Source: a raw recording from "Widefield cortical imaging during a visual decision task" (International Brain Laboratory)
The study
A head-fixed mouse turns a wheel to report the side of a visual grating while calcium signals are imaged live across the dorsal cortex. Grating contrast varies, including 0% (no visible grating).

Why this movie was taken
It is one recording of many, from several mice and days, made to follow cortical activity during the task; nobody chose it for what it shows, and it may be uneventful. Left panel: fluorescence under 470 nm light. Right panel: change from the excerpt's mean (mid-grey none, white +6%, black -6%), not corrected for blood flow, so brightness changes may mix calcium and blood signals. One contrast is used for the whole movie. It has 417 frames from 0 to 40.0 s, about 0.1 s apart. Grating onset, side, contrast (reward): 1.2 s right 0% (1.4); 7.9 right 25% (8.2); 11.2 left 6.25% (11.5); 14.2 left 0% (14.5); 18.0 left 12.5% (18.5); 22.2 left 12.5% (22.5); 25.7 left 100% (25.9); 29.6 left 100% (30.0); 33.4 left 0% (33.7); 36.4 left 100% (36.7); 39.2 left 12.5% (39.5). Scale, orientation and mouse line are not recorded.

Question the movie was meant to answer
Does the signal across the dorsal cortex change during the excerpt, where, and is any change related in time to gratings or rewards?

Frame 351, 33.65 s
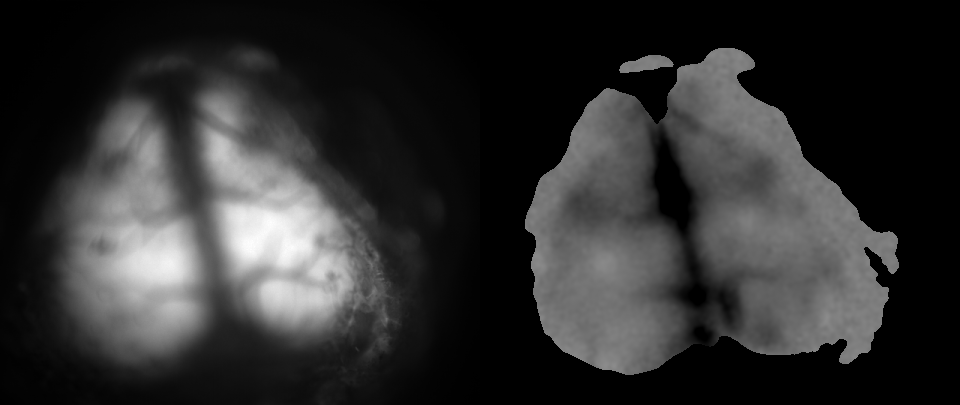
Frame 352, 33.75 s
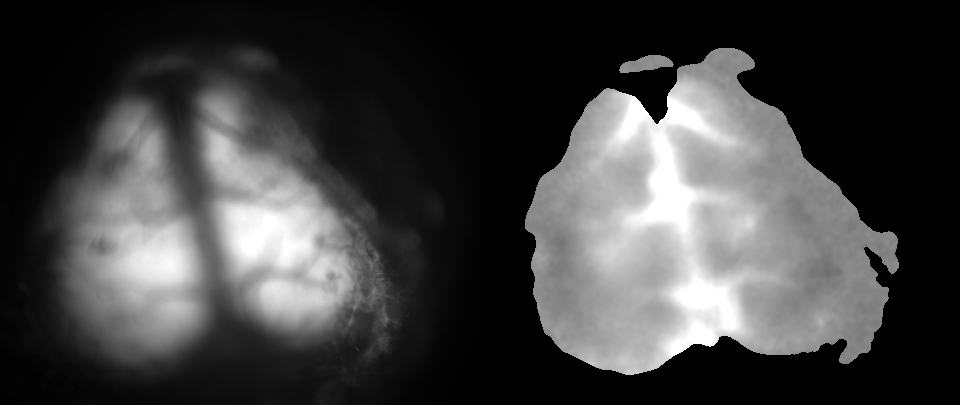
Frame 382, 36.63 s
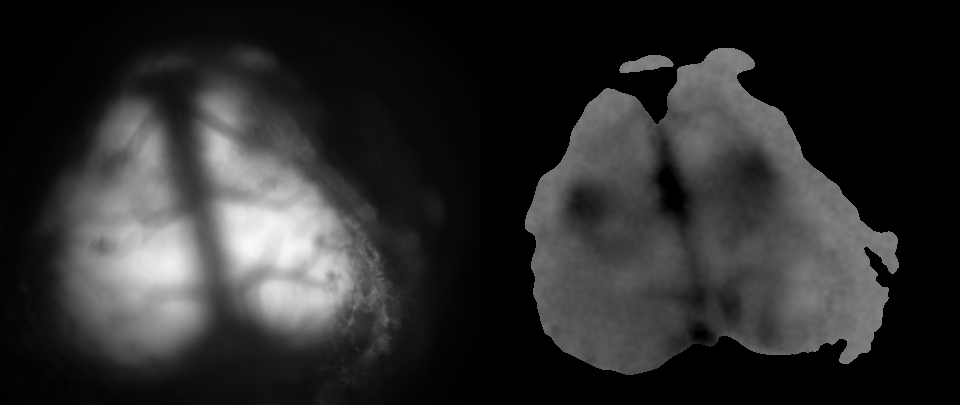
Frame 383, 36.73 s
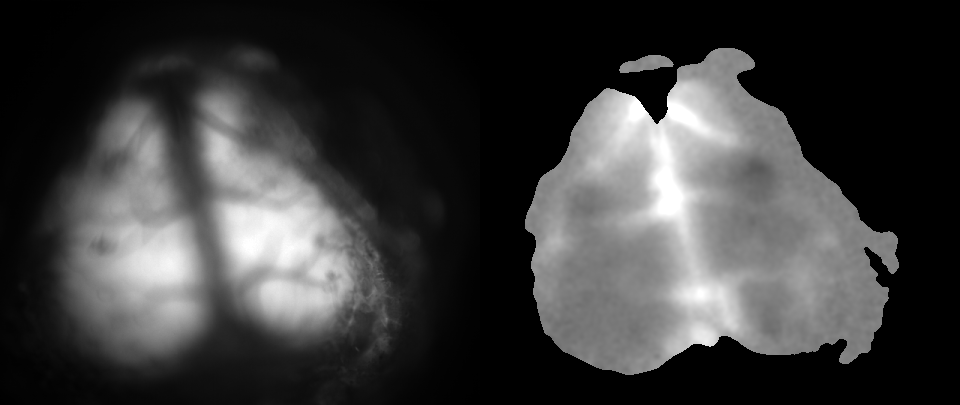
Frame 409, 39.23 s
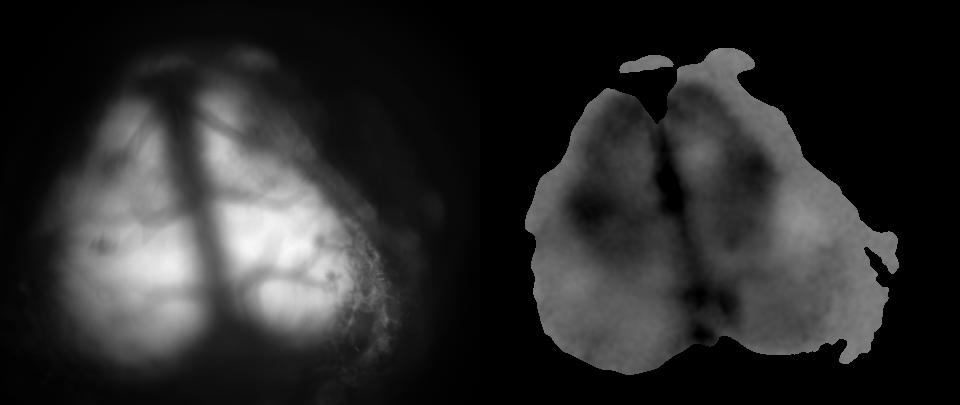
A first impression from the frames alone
The sinus is dark before each trial and flips within 0.1-0.3 s around the choice, regardless of contrast. Seen: the sinus is below its mean before all eleven trials and goes beyond +6% around choice and reward. The flip is similar after 0% (33.75 s) and 100% (36.73 s) contrast, and the rise starts before the listed reward at 18.27, 22.40, 29.90 and 39.33 s. It is too fast and too vessel-shaped for ordinary blood-flow coupling. Inference: stillness followed by movement could change venous blood volume or pressure, or shift the brain in depth. Either would make large veins a readout of the mouse's action, and a strong contaminant of task-aligned signals in medial cortex.

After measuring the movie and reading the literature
Midline brain vein brightens at the mouse's response
In uncorrected brain-surface movies of two of three mice, the dark midline vein brightened within about 0.2 seconds in nearly every trial when the mouse responded, right or wrong; the cause is untested but may be blood leaving the vein or a slight shift of the brain as the animal moves.

While the mouse waits, the midline venous sinus is dim; when it responds, the sinus brightens within one or two 0.1 s frames. In the main movie this held for 11 of 11 responses (chance 0.22 each), with peaks of 9 to 14%. It held for 33/33 responses in three FD_21 movies and 16/19 in two FD_24 movies, but only 3/8 in FD_28, which is near chance. So the claim covers two of three mice.

The cause could not be tested directly: no wheel trace, video, calcium-independent channel, depth or pressure measure comes with the data.

What the sinus follows is clearer. In FD_24 trials with reactions of one second or more, 6 of 6 jump at the response, though 2 of 6 also jump just after the grating. Contrast does not matter in FD_21 (swing 15.2 at 0%, 16.4 at 100%), and the seven errors swing as much as rewards but fade sooner. Some jumps occur with no listed event. Movement is the natural trigger, but that is inference.

The dark waiting period is real, even against the median (11/11), but the IBL task starts a grating only after 400-700 ms of still wheel. It samples stillness by design.

The display exaggerates the vessel shape. In raw counts the jump is a broad medial dome, 14.5 over the sinus and about 13.5 beside it; dividing by the dark sinus makes that 20% against 6-8%. It is not made by averaging or excerpting, since single raw frames show it, and proportional scatter would give equal percentages, yet the sinus exceeds 1.5 times its flank in every FD_21 and FD_24 response.

I tested mechanisms with synthetic images. In FD_21 the sinus deficit shrinks 15% without widening, close to a 15% loss of absorption and unlike blur. In FD_24 the profile is matched better by smooth added light. In-plane movement was a few hundredths of a pixel, too little. I give less venous blood about 50% for FD_21, brain displacement 25%, smooth medial light 20%.

The nearest paper, PMC11931294, reports an early haemoglobin fall in large draining and meningeal veins at locomotion onset. Left as new is the single-trial lock to a wheel-task response, irrespective of contrast and outcome. It is a known kind of effect, and a useful warning for uncorrected medial signals. The sessions' 405 nm, wheel and video data would decide it.

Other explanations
1. Brain displacement or defocus, alone or with blood loss: about 25%. For: vessel contrast drops at the step in all FD_21 movies (-0.013 to -0.016; SD of two-frame differences 0.004-0.005), with small shifts of 0.01-0.04 px. Against: that shift gives about 0.1 count against 14 (inference); synthetic blur strong enough (9 px) widens the sinus by 10% and keeps its area, unlike FD_21. Axial compression or tilt is not tested.
2. Smooth medial light (scattered calcium fluorescence) made vessel-shaped by division: about 20% as the main cause, highest for FD_24 by profile and for FD_28. For: absolute dome, cortical rise in the same frame, additive match in FD_24. Against: rise proportional to baseline would give equal percentages, yet sinus exceeds 1.5x the flank in 33/33 FD_21 and 19/19 FD_24 responses; FD_24 has an absolute ridge at the sinus (7.5 against 4.5-6).
3. Feedback sound or startle: about 3%; jumps also occur without a listed event.
4. Reward or licking: rejected for the flip (7 FD_21 errors swing equally); may explain the longer rewarded plateau (inference).
5. Grating: rejected as the sole trigger; 4/6 long trials have no grating jump.
6. Light leak or gain artefact: about 2%; outside-brain change 0.05-0.18 counts.

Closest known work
Nearest: PMC11931294 (opened). Large draining veins of the sagittal sinus and meningeal veins lose HbT early at locomotion onset, independent of bout size; ICP compression is suggested. Same: site, direction (less blood would look brighter), independence of magnitude. Different: walking bouts, true HbT, trial averages; here a wheel response, single trials, uncorrected fluorescence, no measured movement.
PMC4181491 (opened): abstract; most dural vessels constrict in locomotion (29 vessels, -11.2%), pial vessels dilate. Same direction, no task.
PMC12119086 (opened passages): GFP rises about 1% at locomotion onset in V1, attributed mainly to hemodynamic occlusion; suspects the sagittal sinus in ACC. Same contamination, no sinus trace in a task.
PMC8324299 (opened passages): similar wheel task with 405/470 nm widefield and cortex-wide movement activity; no sinus passage returned.
Left as new: the per-trial lock to a wheel-task response irrespective of contrast and outcome.

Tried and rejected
Grating as sole trigger; reward as cause of the flip; in-plane motion as sufficient; pure blur in FD_21, tested against synthetic blur, absorption, gain and offset. Sinus leading the cortex: no lag resolved at 0.1 s. Lick rhythm: broad spectrum, no clear peak. Results against the reading: FD_28 3/8 hits; FD_24 06-07 missed 3/11 and was dark beforehand in only 7/11 by the median; one of its trials had the biggest step 0.7 s before the outcome; 2/6 long trials also jumped after the grating; the FD_24 profile matched added light.

